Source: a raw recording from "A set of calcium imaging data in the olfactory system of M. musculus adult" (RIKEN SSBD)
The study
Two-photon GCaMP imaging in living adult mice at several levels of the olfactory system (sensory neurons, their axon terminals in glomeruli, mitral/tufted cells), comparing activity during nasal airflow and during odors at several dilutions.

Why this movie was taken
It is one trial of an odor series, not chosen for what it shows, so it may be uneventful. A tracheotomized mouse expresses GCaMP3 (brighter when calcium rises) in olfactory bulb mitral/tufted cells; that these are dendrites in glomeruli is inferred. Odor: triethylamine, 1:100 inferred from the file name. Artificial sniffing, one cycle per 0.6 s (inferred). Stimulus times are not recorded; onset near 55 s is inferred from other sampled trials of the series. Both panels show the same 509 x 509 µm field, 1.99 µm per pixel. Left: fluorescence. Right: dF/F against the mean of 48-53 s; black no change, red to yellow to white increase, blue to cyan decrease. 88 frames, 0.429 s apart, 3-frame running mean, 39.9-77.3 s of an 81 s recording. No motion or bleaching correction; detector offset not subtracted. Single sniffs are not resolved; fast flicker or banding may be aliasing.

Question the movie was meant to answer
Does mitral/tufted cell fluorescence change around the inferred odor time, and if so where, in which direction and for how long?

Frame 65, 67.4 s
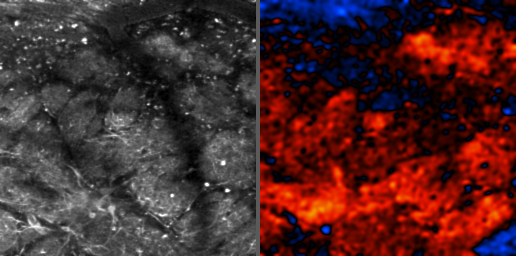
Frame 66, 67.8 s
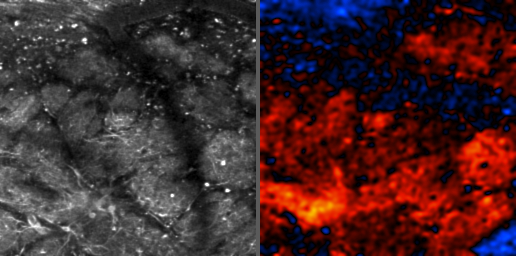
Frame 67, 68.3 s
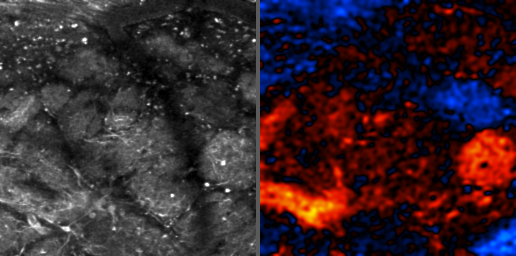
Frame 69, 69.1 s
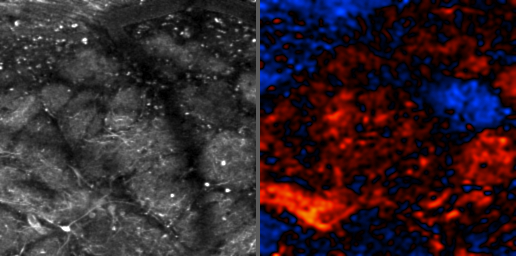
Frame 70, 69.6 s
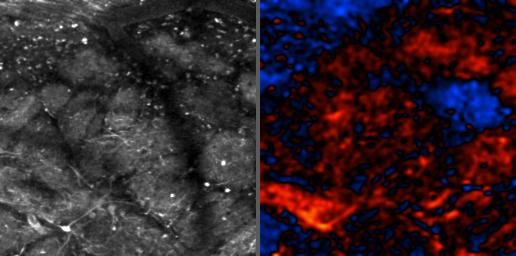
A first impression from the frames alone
Late rise during the collapse: possible release from saturation or depolarization block as odor thins. Seen: after declining steadily from its peak, this glomerulus climbs from about 18% at 67.0 s to about 31% at 68.3 s, sharply outlined as its surroundings fall, then fades by about 70.4 s. It was also delayed by a few tenths of a second at onset, but delayed odor clearance alone would prolong a signal, not raise it. Inference: at a strong 1:100 stimulus, its receptor neurons or tufts may be partly silenced by depolarization block or strong inhibition, so falling odor moves them back through their best range. Rebound or release from lateral inhibition are alternatives. The notes report recurrence in both repeats.

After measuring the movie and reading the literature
A few smell-map units brighten as odor ends
As a strong odor response collapses across a mouse's smell map, one round unit and a couple of other regions brighten for about a second before fading, in three of three recordings of the same field, for reasons these recordings cannot settle.

Seen. During strong triethylamine most of the imaged olfactory bulb brightens near 55.5 s, declines, and collapses around 67-68.5 s. In 3 of 3 trials the named round glomerulus brightens during that collapse (+21, +33, +15 points) and then fades. In main it goes from 27 to 48% between 67.0 and 68.3 s, against at most 9 points in baseline. Across the field, 4 of 36 responding units do this in all three trials, two of them pieces of this glomerulus, so about three regions. All trials are one field, odor and inferred dilution.

Could processing have made it? A running mean cannot turn a steady fall into a rise, but it blurs timing by about one frame each way. Undoing it keeps the rise. Sniff aliasing would give a wiggle of about 1.5 s, cut to about a fifth by the mean (calculation), and would not favour offset in all trials. Shifts are at most half a pixel. The dF/F colour scale does not create it, since the gray panel shows it too. The baseline division affects size, not direction. The excerpt (39.9-77.3 s) includes both sides of the event.

Untested: the cause. Deciding tests (dilution series, axon imaging, odor trace) cannot be run on the movies offered. Those that could be run do not support my preferred reading, disinhibition. Rise size is negatively related to the fall of nearby units (-0.45, -0.75, -0.47), though that measure is partly built in. Late onset marks only 1 of 4 rising units in every trial (p=0.21). In trial 5 the rise begins when other units have barely fallen. A late upper-right glomerulus does not rise. I therefore lower disinhibition to about 35%, with a sweep back through a best concentration close behind.

The reader's depolarization block is neither shown nor excluded. The strongly sustained lower-right glomerulus never rises, which speaks against it, but in main its peak is no higher than that of the named glomerulus, so the argument is limited.

Print. The source paper was not readable, so figure S4 may show this. The nearest paper opened reports OFF responses in 2% of 91 responding glomerular regions (PMC3578271); decrement-preferring mitral/tufted cells are also known (PMC6397952). What remains as new is narrow: a repeatable offset bump following a strong ON response in mitral/tufted glomeruli, about three regions in one field. A clean case of a known kind, with an open mechanism.

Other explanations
1. Falling odor moves a non-monotonic glomerulus back through its best range via local or lateral inhibition: about 25%. For: increase-then-decrease glomeruli are common (PMC11908152), and this does not require the neighbours to fall first. Against: they tend to be the high-sensitivity ones, which late onset does not suggest (inference). Test needed: dilution series.
2. Depolarization block or receptor saturation (reader's lead): about 15%. For: strong odor, early peak then decline; a rise beginning with or before the collapse is compatible with it. Against: the lower-right glomerulus, early and with the highest sustained signal, does not rise in 0 of 3 trials it was tested, i.e. it never rose. That argument is limited: in main its peak (168%) is slightly below the named glomerulus's (172%), and one part of the named glomerulus has a high peak in main (225%). Test needed: axon imaging, dilution series.
3. Intrinsic or decrement-selective OFF response or post-inhibitory rebound: about 12%. For: reported in the bulb (PMC6397952, PMC3578271). Against rebound: the units were above baseline just before offset.
4. Stimulus cause: valve or flow change, airflow-driven response, uneven odor clearance: about 10%. No odor or flow trace. A second pulse seen by all glomeruli is unlikely because most fall.
5. Motion, aliasing or display artefact: about 3%. See full report.

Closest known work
Nearest: PMC3578271 (opened), two-photon calcium imaging in mouse bulb; OFF responses in 3% of responding juxtaglomerular cells and 2% of 91 responding glomerular regions. Same: transient glomerular rise at odor offset in a small minority. Differs, and what is left as new: bulk dye, 2-s odor, OFF counted as a type separate from ON; here a late bump follows a strong ON response in mitral/tufted glomeruli.
PMC6397952 (opened): a subset of mitral/tufted cells prefers concentration decrements; adaptation, intrabulbar circuits or cortical feedback proposed. Spiking, no glomerular map.
PMC11908152 (opened): nearly half of mitral/tufted glomeruli are increase-then-decrease with concentration, explained by inhibition; no offset dynamics in passages read.
PMC8059884 (passages): glutamate signals returning slowly after offset; no rise at offset in passages read.
PMC3610170 (passages): apparent offset responses from sniff bursts in awake mice; here sniffing is artificial (inferred).
PMC4219419, PMC8474650, PMC8127944, PMC6597857 (passages): no matching offset rise in passages read.
PMC6666444 and PMC3098702: not openable.

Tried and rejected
Latency as a predictor: pixels favour it (45% of the latest pixels rise by more than 5 points in all trials against 11% of the rest; pixel Spearman 0.36, 0.24, 0.19), but pixels are not independent, and units do not establish it (Fisher p=0.21; cross-trial latency to rise 0.17, 0.39, 0.36, p=0.33, 0.02, 0.03). Neighbour fall: negative. Peak size: pixel Spearman -0.20 to 0.08. Depth of decline: centre ROI falls to 8-14% of peak but rises only 3-6 points. Negative link with pre-offset level (-0.50 to -0.58) is partly built in and not used. My earlier statement that the rise is in the same frame as the neighbours' collapse is withdrawn: undoing the average puts it one or two frames after the lower-right fall in main and before or with it in trial 5.

